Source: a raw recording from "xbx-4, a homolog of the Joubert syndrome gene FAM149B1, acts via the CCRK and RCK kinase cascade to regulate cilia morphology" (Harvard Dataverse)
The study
The authors film GFP-tagged XBX-4 in sensory cilia of live worms, wild type or dyf-18 mutant (DYF-18 is the worm's CCRK kinase), and use kymographs to quantify particle velocities. The collection covers amphid and AWA cilia in the head and phasmid cilia in the tail. All deposited recordings are included, both those used for kymographs and those filed as not moving or discarded.

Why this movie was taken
It is one of several recordings of the head of a dyf-18 mutant at the amphid cilia. Grey is GFP::XBX-4, expressed from the xbx-4 promoter (promoter and tag order inferred from the file name); dendrites and tissue autofluorescence may also appear. Single-plane, one-channel (488 nm) time-lapse: 488 frames, 0.301 s apart, 0 to 146.5 s; 512 x 512 px, 0.133 µm per pixel. No stimulus is recorded; age, immobilisation and body orientation are unknown. Contrast is fixed with gamma 0.5, so the brightest spots may clip; there is no bleach correction. The stack was probably motion-aligned before deposit, so shifting black edges and whole-image jumps or rotations may be artefacts.

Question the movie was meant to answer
Where is GFP::XBX-4 in amphid cilia lacking normal DYF-18, and do any particles move along them, and if so how?

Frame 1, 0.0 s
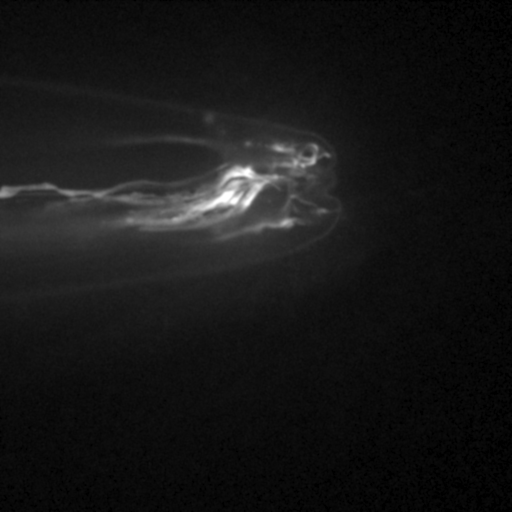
The amphid is a paired chemosensory organ in the head. Each side's neurons send dendrites to the nose, where most end in slender cilia bundled in a channel formed by glia and open to the outside. In wild-type worms, channel cilia are several micrometres long: a transition zone, a doublet-microtubule middle segment and a singlet-microtubule distal segment. Kinesin-II and OSM-3 carry intraflagellar transport (IFT) trains outward, at roughly 0.7 µm/s in the middle segment and faster distally, and dynein returns them. The kinase DYF-18, acting with DYF-5, helps restrain cilium length and regulate these motors. The experiment asks where XBX-4 sits, and whether it travels, without normal DYF-18.

Here GFP::XBX-4 fills a converging bundle behind the nose, brightest in several parallel rods that narrow toward the tip, probably cilia and their bases. Fainter strands trail backward, probably dendrites, so the protein does not appear confined to cilia. The labelled bundle spans about 20 µm, longer than a normal channel cilium, so it probably includes distal dendrites, and crowding hides the ciliary base. Nearer the lips, a small ring and thin branches also carry signal; they may be displaced or curled cilia, or endings of other sensory neurons. One frame cannot show whether any XBX-4 is moving.

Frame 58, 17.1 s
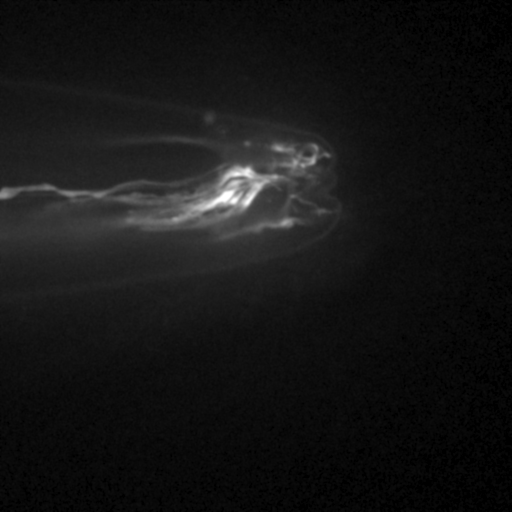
The cilia and dendrites hold essentially the same XBX-4 distribution over these 17 s: the parallel rods stay brightest, the trailing strands stay labelled, and no patch of protein visibly builds up or empties. At wild-type speed an IFT train would cover about 12 µm in this time, enough to cross a whole channel cilium. The steady pattern therefore means either that most XBX-4 is held in place, perhaps on the axoneme or membrane, or that arriving and departing molecules balance.

The pattern alone cannot separate the two. Successive moments are only 0.3 s apart, close enough to follow a train, and none stands out on the rods or dendrites, but weak particles would be hard to pick out against several overlapping bright rods. The ring and branches near the lips also keep their shape, so they are lasting structures rather than passing vesicles, which fits curled or displaced endings without proving it. An overall dimming of about a tenth is probably bleaching rather than protein leaving.

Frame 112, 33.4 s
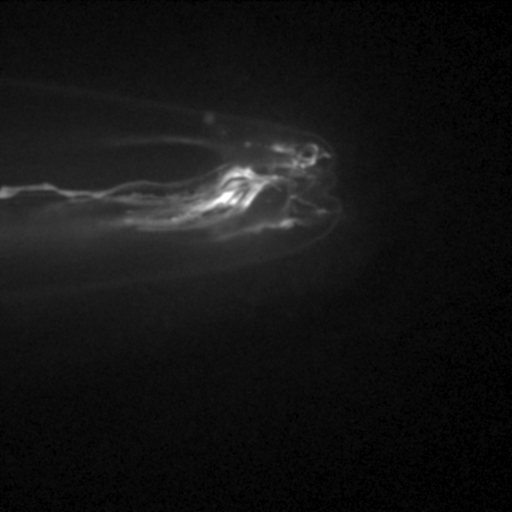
The amphid neurons did not visibly redistribute XBX-4 over these 16 s, so the steady state now extends to about half a minute. The ciliary rods keep their order. The brightest is saturated, so its level cannot be judged, but the others dim together by roughly a tenth, as bleaching would do, rather than one gaining at another's expense. The swellings along the trailing dendrite stay in place, so these are probably local thickenings or held protein rather than travelling vesicles.

The isolated small spot behind the ring near the lips is more informative, because it sits on a dark background. A cargo moving steadily at 0.7 µm/s would have gone about 11 µm, yet this spot stays put. It is therefore not a moving train, and may be the base of another sensory ending or a process seen end-on. This stable pool does not rule out a small mobile fraction inside the crowded rods, so whether XBX-4 still rides IFT without normal DYF-18 remains open.

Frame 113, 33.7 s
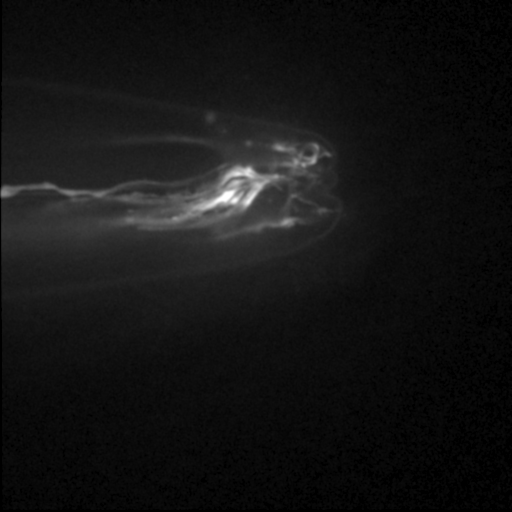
The amphid neurons did not visibly redistribute XBX-4 in this single 0.3 s step. The bright rods, trailing dendrites and ring near the lips all keep their form and relative brightness, and no particle separates from the held pool. Every structure steps forward and sideways together by about 0.1 µm each way: the rods and dendrites just as much as the ring, the isolated spot behind it and the spot near the body wall. A rigid jump of the whole head between two frames is most likely a correction made in aligning the recording, not transport and probably not movement by the worm.

The size of that jump matters: a train at the wild-type middle-segment speed would advance about 0.2 µm in the same time. One step therefore cannot tell IFT from a shift of the whole head. A real train would have to keep advancing along one cilium relative to its neighbours over many frames. This interval neither supports nor weakens the idea that a small XBX-4 fraction still travels without normal DYF-18.

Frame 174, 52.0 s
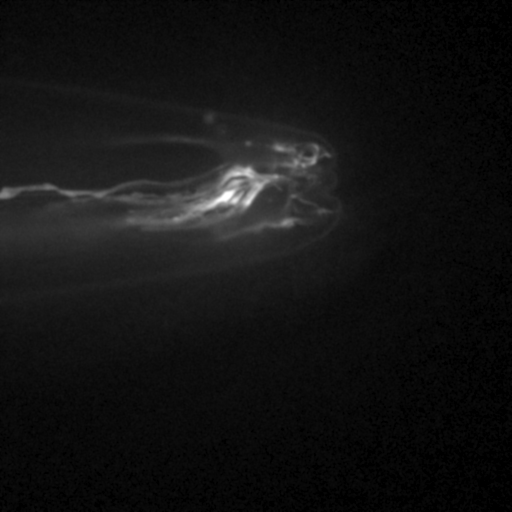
The amphid neurons keep XBX-4 in the same places for another 18 s, which extends the steady state to about 52 s. The ciliary rods keep their order, and the ring and branches near the lips persist.

The dendrites add the clearest evidence here. The swellings on the trailing strand and a small bright bead on the fainter strands just behind the rods hold their positions along the processes. Vesicles carried steadily at about 1 µm/s, a typical motor speed, would have left the region, so these are more likely fixed varicosities or anchored protein, though paused cargo is possible.

Between about 35 and 42 s the head probably tilts briefly and then settles. The bead, the branches near the lips and the faint companion of the body-wall spot all blur together and then sharpen again, while the rear of the dendrite swings sideways by about 0.2 µm and then back past its starting line by a similar amount. Protein leaving and returning would not act on separate tissues at once.

Most visible XBX-4 thus seems to be a stable pool without normal DYF-18, and no train stands out at 0.3 s steps, although weak ones could be hidden inside the overlapping rods.

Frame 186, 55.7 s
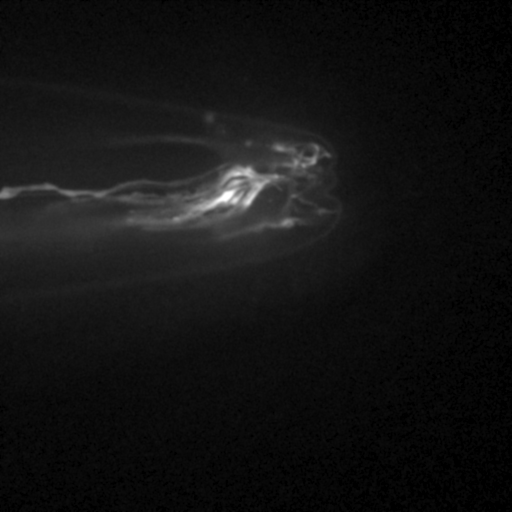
The amphid neurons did not visibly redistribute XBX-4 over these 3.7 s. The ciliary rods keep their order and relative levels, and the bead on the strands behind them, the dendritic swellings and the ring near the lips all stay in place. The thin branches near the lips look slightly softer, which a small focus drift in this single plane could explain without protein leaving them.

This interval is more telling than the earlier ones because it can be followed in steps of about 0.6 s. In that time a train at the wild-type middle-segment speed would advance only about 0.4 µm, so a bright one could be tracked from step to step, and none stands out. That modestly strengthens the case that most visible XBX-4 is not in bright moving trains without normal DYF-18. Faint trains could still be hidden by the overlapping rods, and an exchange of molecules that leaves the overall pattern unchanged would also go unseen.

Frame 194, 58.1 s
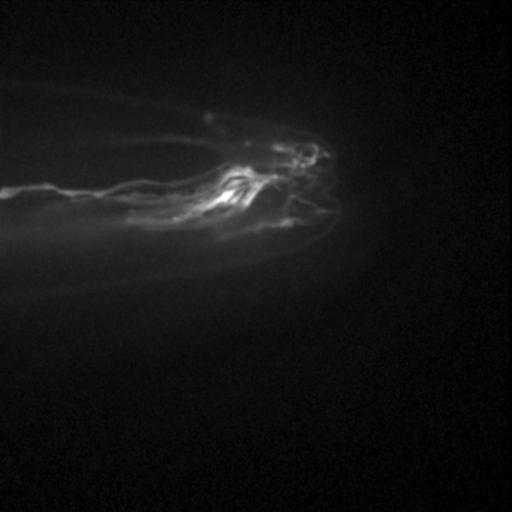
The amphid neurons did not visibly redistribute XBX-4 over these 2.4 s. The ciliary rods keep their order and relative levels, and the bead on the strands behind them stays with its neighbours, although a train at the wild-type middle-segment speed would have advanced about 1.7 µm. The rods, the bead, the isolated spot behind the ring and the spot near the body wall all end slightly farther back, by less than 0.15 µm. Such a small shift shared by every structure, rods included, fits slight head movement or alignment error rather than retrograde transport.

The thin branches near the lips look slightly crisper again, which supports the earlier reading that their softening was focus drift and not loss of protein. The held pool therefore persists without normal DYF-18. Faint trains within the overlapping rods, or balanced exchange of molecules, remain untested.

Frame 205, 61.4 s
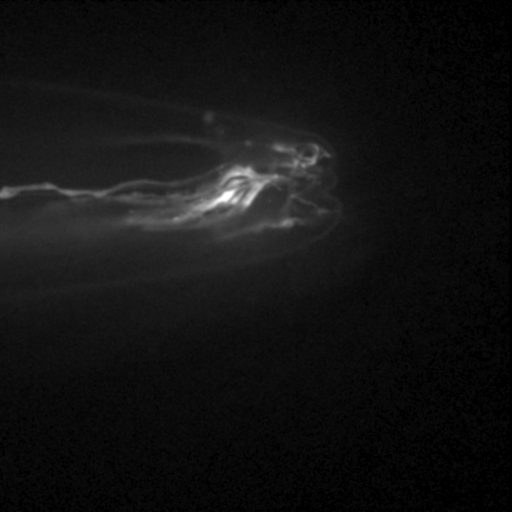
The amphid neurons did not visibly redistribute XBX-4 over these 3.3 s, so the steady state now lasts just over a minute. The ciliary rods, the bead behind them and the swellings on the trailing dendrite keep their places and relative levels, with no change beyond frame-to-frame flicker. A train at the wild-type middle-segment speed would have advanced about 2.3 µm.

A faint speck in the dark gap between the rods and the thin branches near the lips is in the same place at both ends of the interval. Like the isolated spot behind the ring, it is probably a fixed bit of a sensory ending rather than moving cargo, though it is too dim to be sure. Without normal DYF-18, most visible XBX-4 still behaves as a held or balanced pool, and the overlapping rods could still hide faint trains.

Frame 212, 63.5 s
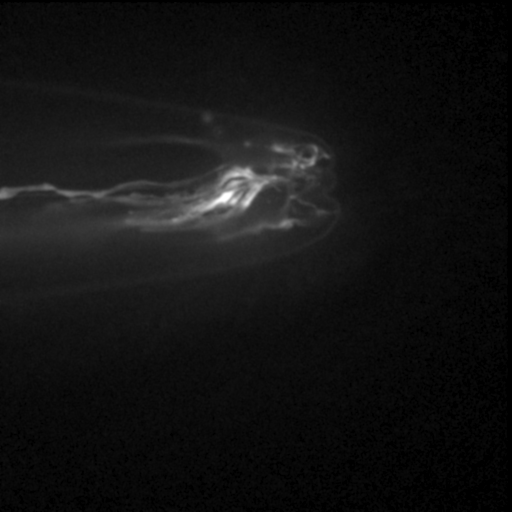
The amphid neurons did not visibly redistribute XBX-4 over these 2.1 s, so the held or balanced pool persists without normal DYF-18. The ciliary rods keep their order and relative levels, and no bright particle advances along them, although a train at the wild-type middle-segment speed would have covered about 1.5 µm.

The bead on the strands behind the rods stays at the same place and stands out from its strand as clearly as before, apart from frame-to-frame flicker, so no cargo leaves it. The whole head, rods included, steps sideways and backward by a little over 0.1 µm each way, again fitting an alignment step rather than transport. Faint trains hidden by the overlapping rods remain possible.

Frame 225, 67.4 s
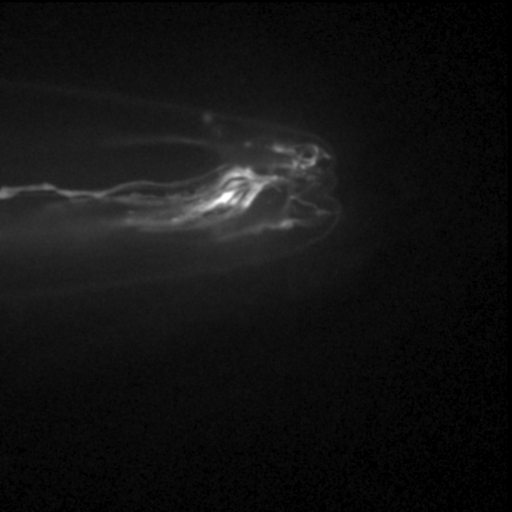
The amphid neurons hold XBX-4 in the same pattern for another 3.9 s, while a train at the wild-type middle-segment speed would have advanced about 2.7 µm. The ciliary rods keep their order and relative levels, and no bright particle advances along them. The bead on the strands behind the rods keeps its place and becomes only slightly less sharp, which a small focus change would explain.

The one clear mover is not IFT. A faint speck comes into view at the body edge, between the nose and the fixed spot there, at about 64.7 s. It runs tailward along the edge past that spot, swings outward, shows a curved outline at about 66.8 s and is gone by 67.4 s. It covers roughly 15 µm in 2.4 s, about 6 µm/s and faster at first, well above IFT speeds, and most of its path lies outside the body. It is probably a bacterium or debris carried in the surrounding fluid. It says nothing about XBX-4 transport without normal DYF-18, and faint trains within the rods remain possible.

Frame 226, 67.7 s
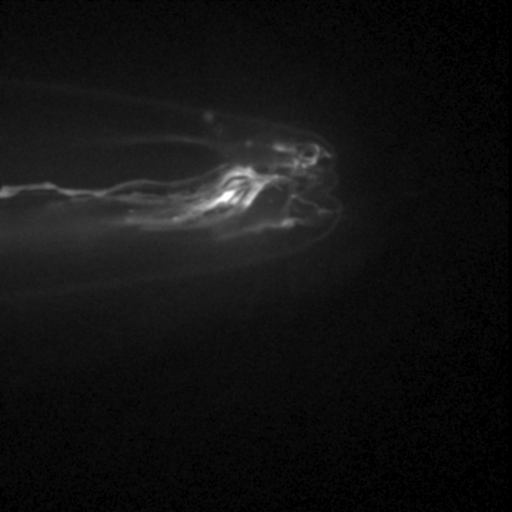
The amphid neurons did not visibly redistribute XBX-4 in this single 0.3 s step. The ciliary rods keep their order and relative levels, and no particle separates from them. The rods, the bead behind them, the isolated spot behind the ring, the spot near the body wall and the thin branches near the lips all step together by about 0.1 µm forward and 0.1 µm sideways. The trailing dendrite also moves sideways, across its own length, which transport along it could not produce.

A rigid step shared by separate tissues fits an alignment correction, or at most a slight head movement. It again matches the roughly 0.2 µm that a train at the wild-type middle-segment speed would cover, so this step cannot reveal or exclude faint trains. The held or balanced pool simply persists without normal DYF-18.

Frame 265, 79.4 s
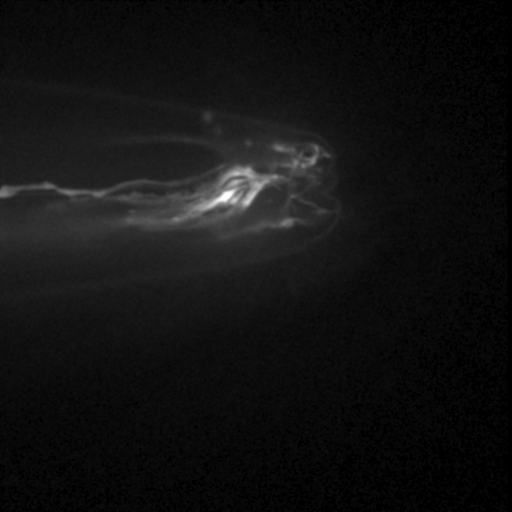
The amphid neurons keep XBX-4 in the same pattern for another 11.7 s, so the held or balanced pool now lasts about 79 s without normal DYF-18. A train at the wild-type middle-segment speed would have covered about 8 µm, more than the length of a typical channel cilium. Yet the ciliary rods keep their order, and the bead behind them does not advance.

The faint speck in the gap between the rods and the thin branches is still in place, which strengthens the reading that it is a fixed bit of a sensory ending. The bead sharpens slightly while the small dot on the strands farther back does not, which fits a slight change of focus across tissue at different depths better than protein moving between them. No train stands out on the rods at 0.3 s steps, but weak ones could still be hidden where several rods overlap.

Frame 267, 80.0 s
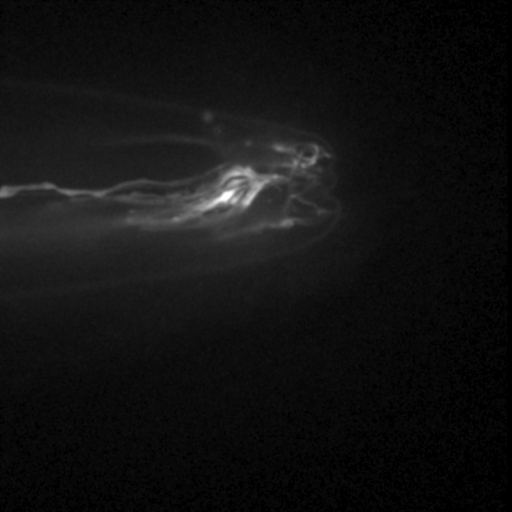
The amphid neurons did not visibly redistribute XBX-4 over these 0.6 s, so the held or balanced pool simply persists without normal DYF-18. The ciliary rods keep their order and relative levels, and no particle advances along them, though a train at the wild-type middle-segment speed would have gone only about 0.4 µm and a faint one could be missed.

The whole head, rods included, steps sideways by about 0.1 µm for a single frame and returns. Because the rods, dendrites, ring and body-wall spot all move equally and then come back within a fraction of a second, this is an alignment step or at most a tiny wobble, not transport. The dot on the strands farther back and the fine processes near the ring change no more than frame-to-frame noise.

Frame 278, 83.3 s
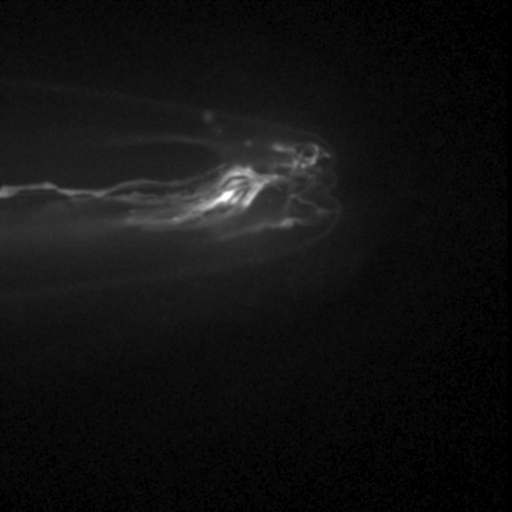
The amphid neurons did not visibly redistribute XBX-4 over these 3.3 s, so the held or balanced pool now lasts about 83 s without normal DYF-18. The ciliary rods keep their order and relative levels, and the bead behind them and the swellings on the trailing dendrite stay in place, although a train at the wild-type middle-segment speed would have advanced about 2.3 µm. The ring, the isolated spot behind it and the branches near the lips also hold their positions.

The head itself was unusually still here, with little of the shared slippage seen earlier, so a bright particle leaving a rod or dendrite should have been easier to notice, and none appears. That slightly strengthens the case against bright, isolated trains. It does not exclude faint trains within the overlapping rods, or molecules exchanging without changing the overall pattern.

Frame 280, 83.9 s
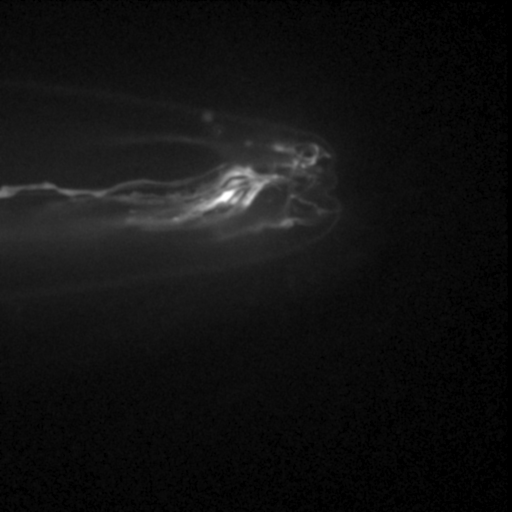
The amphid neurons did not visibly redistribute XBX-4 over these 0.6 s, so the held or balanced pool persists without normal DYF-18. The ciliary rods keep their order and relative levels, the bead behind them stays put, and no particle separates from either. A train at the wild-type middle-segment speed would have gone only about 0.4 µm, so a faint one could still be missed.

The brief stillness ends with a one-frame sideways step. The rods, dendrites, ring, branches and body-wall spot all slip together by about 0.1 µm, then return by the end. Reversing within a fraction of a second, and shared equally by the rods and separate tissues, this fits an alignment step or a tiny wobble, as at 80.0 s. Motor-driven cargo would instead advance along its own cilium.

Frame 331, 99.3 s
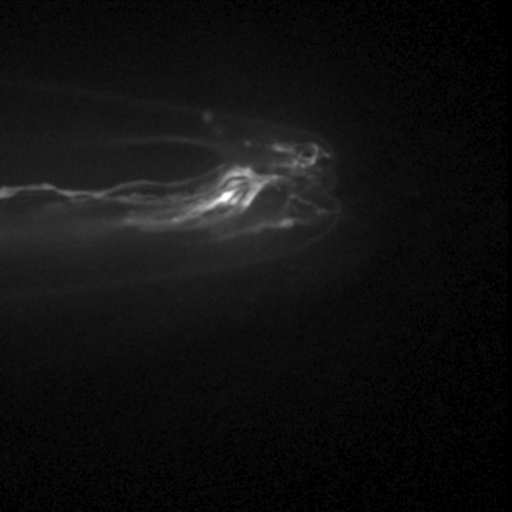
The amphid neurons keep XBX-4 in the same pattern for another 15.4 s, extending the held or balanced pool to about 99 s without normal DYF-18. A train at the wild-type middle-segment speed would have covered about 11 µm, more than a whole channel cilium, yet the ciliary rods keep their order. Protein neither piles up at the rod tips nor drains from their bases, so any delivery and removal must be nearly matched, or most molecules are anchored. Most of the unsaturated rods have dimmed to about half their starting level; bleaching, plus a slow focus drift that has also blurred the ring and isolated spot since the start, explains this better than export.

The bead behind the rods and the faint speck in the gap stay in place. The thin branch near the lips, which runs alone on a dark background, gives the one hint of traffic: since about 43 s its weak brightness ripples drift toward the nose more than back, at roughly 0.4 to 0.7 µm/s, close to the middle-segment IFT speed. The effect is only a little above chance, so it may be sparse transport in a single ending or coincidence.

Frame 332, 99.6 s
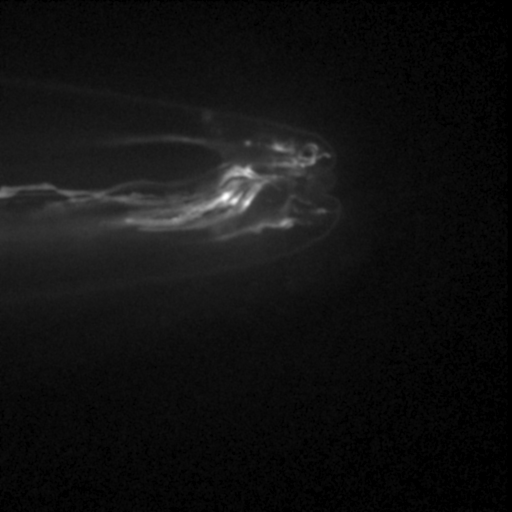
The amphid neurons probably did not move XBX-4 here. Instead, the head or the focus shifted abruptly, so the single plane now cuts the bundle at a different depth. Within 0.3 s the body-wall spot, the middle of the thin branch near the lips, the brightest rod and the front of its neighbour fade, while the isolated spot behind the ring, the branch's outer tip and foot, the ring and the rear ends of the strands sharpen, some nearly doubling in brightness. Motor cargo would cover only about 0.2 µm in that time, so it could not cause changes across more than 20 µm of separate tissues. Several of the structures that sharpen had been blurring slowly since the start, so the jump reverses and overshoots that drift.

The new plane shows the anatomy more clearly. Short bright patches lie side by side on neighbouring rods at their rear, where brighter points were already visible at the start, and are perhaps ciliary bases enriched in XBX-4, though no base marker confirms this. The rods' earlier levels therefore partly reflected focal depth, and brightness across this jump cannot be used to judge transport without normal DYF-18.

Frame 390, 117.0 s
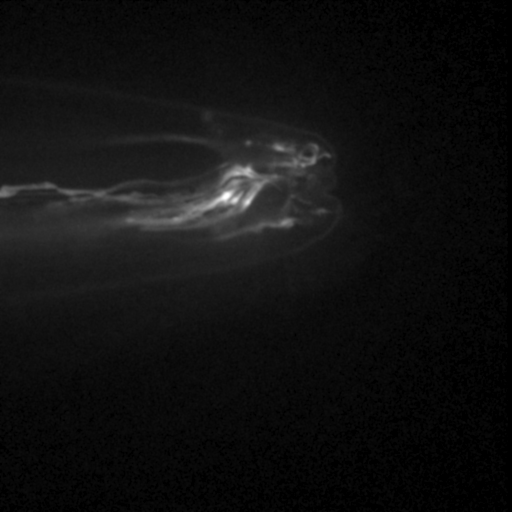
The amphid neurons keep XBX-4 in much the same pattern for 17 s, so the focal plane reached at 99.6 s is not a brief wobble. The short bright patches lying side by side on neighbouring rods are the useful new test: they stay in place and keep their order, although a train at the wild-type middle-segment speed would have gone about 12 µm. They are therefore local concentrations of XBX-4 rather than trains caught in passing. Their alignment across neighbouring cilia still suits ciliary bases, where protein could be anchored or could wait for entry, but dense overlap of rods could also brighten them.

The ring, the isolated spot behind it and the trailing dendrites also hold position. The patches, the isolated spot and the rear ends of the strands, all of which brightened at the jump, dim by about a tenth to a fifth, while the brightest rod, which had faded, recovers a little. Focus already sliding back, with some bleaching, explains that opposite change better than export. No directed movement through the patches is apparent at 0.3 s steps, though weak trains or balanced exchange remain possible without normal DYF-18.

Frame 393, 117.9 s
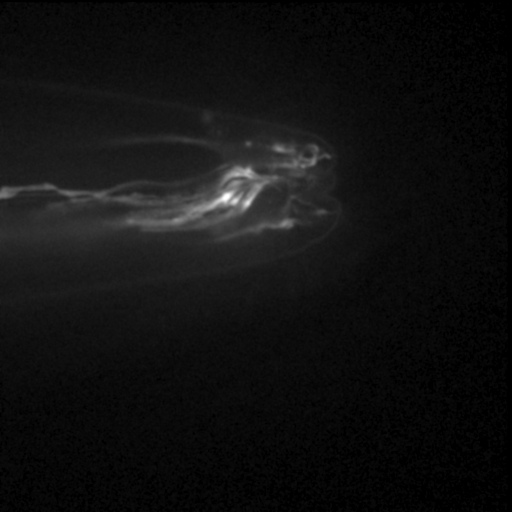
The amphid neurons did not visibly redistribute XBX-4 over these 0.9 s, so the held or balanced pool persists without normal DYF-18. The short bright patches on neighbouring rods keep their order and their places relative to one another through every 0.3 s step, although a train at the wild-type middle-segment speed would have advanced about 0.6 µm. No particle visibly leaves the front of a patch or arrives from the dendrite side. That modestly supports local concentrations of XBX-4, possibly at ciliary bases, over trains caught in passing, but the interval is too short to exclude faint or infrequent departures.

The whole head, patches included, hops sideways by about 0.1 µm, back, and sideways again in three successive frames. Equal hops in the rods, dendrites, ring and body-wall spot are alignment steps rather than transport, and no structure gains or loses signal beyond frame-to-frame noise.

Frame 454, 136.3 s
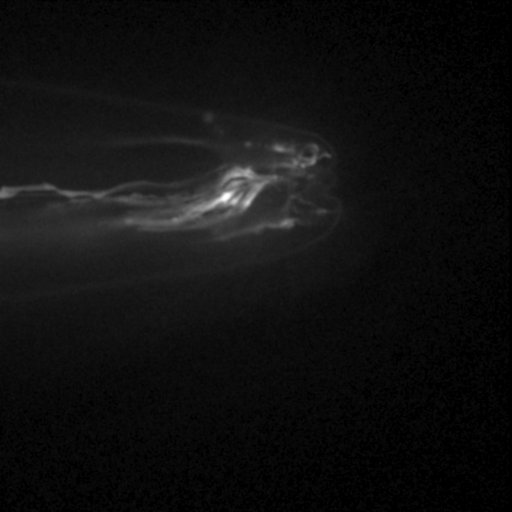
The amphid neurons keep XBX-4 in the same arrangement for another 18 s, so the held or balanced pool now lasts about 136 s without normal DYF-18. A train at the wild-type middle-segment speed would have covered about 13 µm, yet the short patches on neighbouring rods hold their positions and order, as do the trailing dendrites and the ring near the lips.

The neighbouring patches dim by roughly a sixth and become less distinct relative to the brightest one. The front of the rods and the trailing dendrite, which had faded at 99.6 s, hold or slightly regain their signal despite bleaching. Over the same period the body-wall spot grows clearer while the isolated spot behind the ring fades. These changes together reverse part of the 99.6 s jump across separate tissues, so a slow focus drift back toward the earlier plane, with some bleaching, explains the dimming better than XBX-4 leaving the patches, although a small loss cannot be excluded. No train is apparent on the rods at 0.3 s steps, but weak ones could be hidden by overlap.

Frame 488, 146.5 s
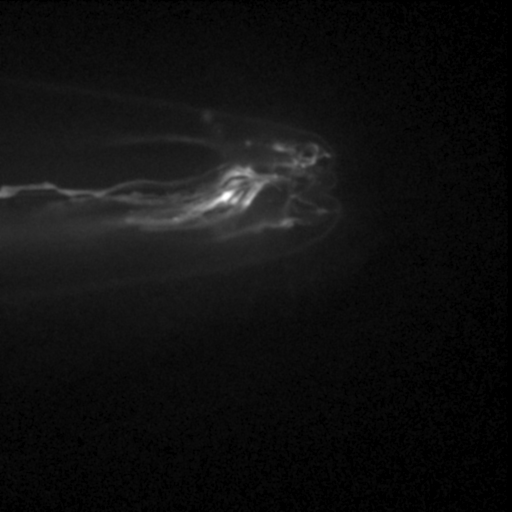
The amphid neurons end the recording with XBX-4 in essentially the same arrangement. Over these 10 s a train at the wild-type middle-segment speed would have covered about 7 µm, yet the short patches on neighbouring rods, the bead behind them and the trailing dendrites hold their places. The patches also do not visibly keep dimming, which argues against steady export and fits the earlier focus explanation. All structures shift by less than 0.2 µm, within the usual wobble and alignment steps.

Across the movie, then, XBX-4 without normal DYF-18 occupies probable cilia, their bases and dendrites, mostly as a pool that is anchored or replaced as fast as it leaves. No directed movement appears along the rods or dendrites at 0.3 s steps, where spots a tenth as bright as the local signal, passing every few seconds, should have shown; weaker trains could hide where rods overlap. The isolated branch near the lips gave a weak hint of movement toward the nose before 99 s, but not after the focus jump. Photobleaching recovery would separate anchoring from exchange. Only matched comparison with wild type can show whether losing DYF-18 causes this pattern.

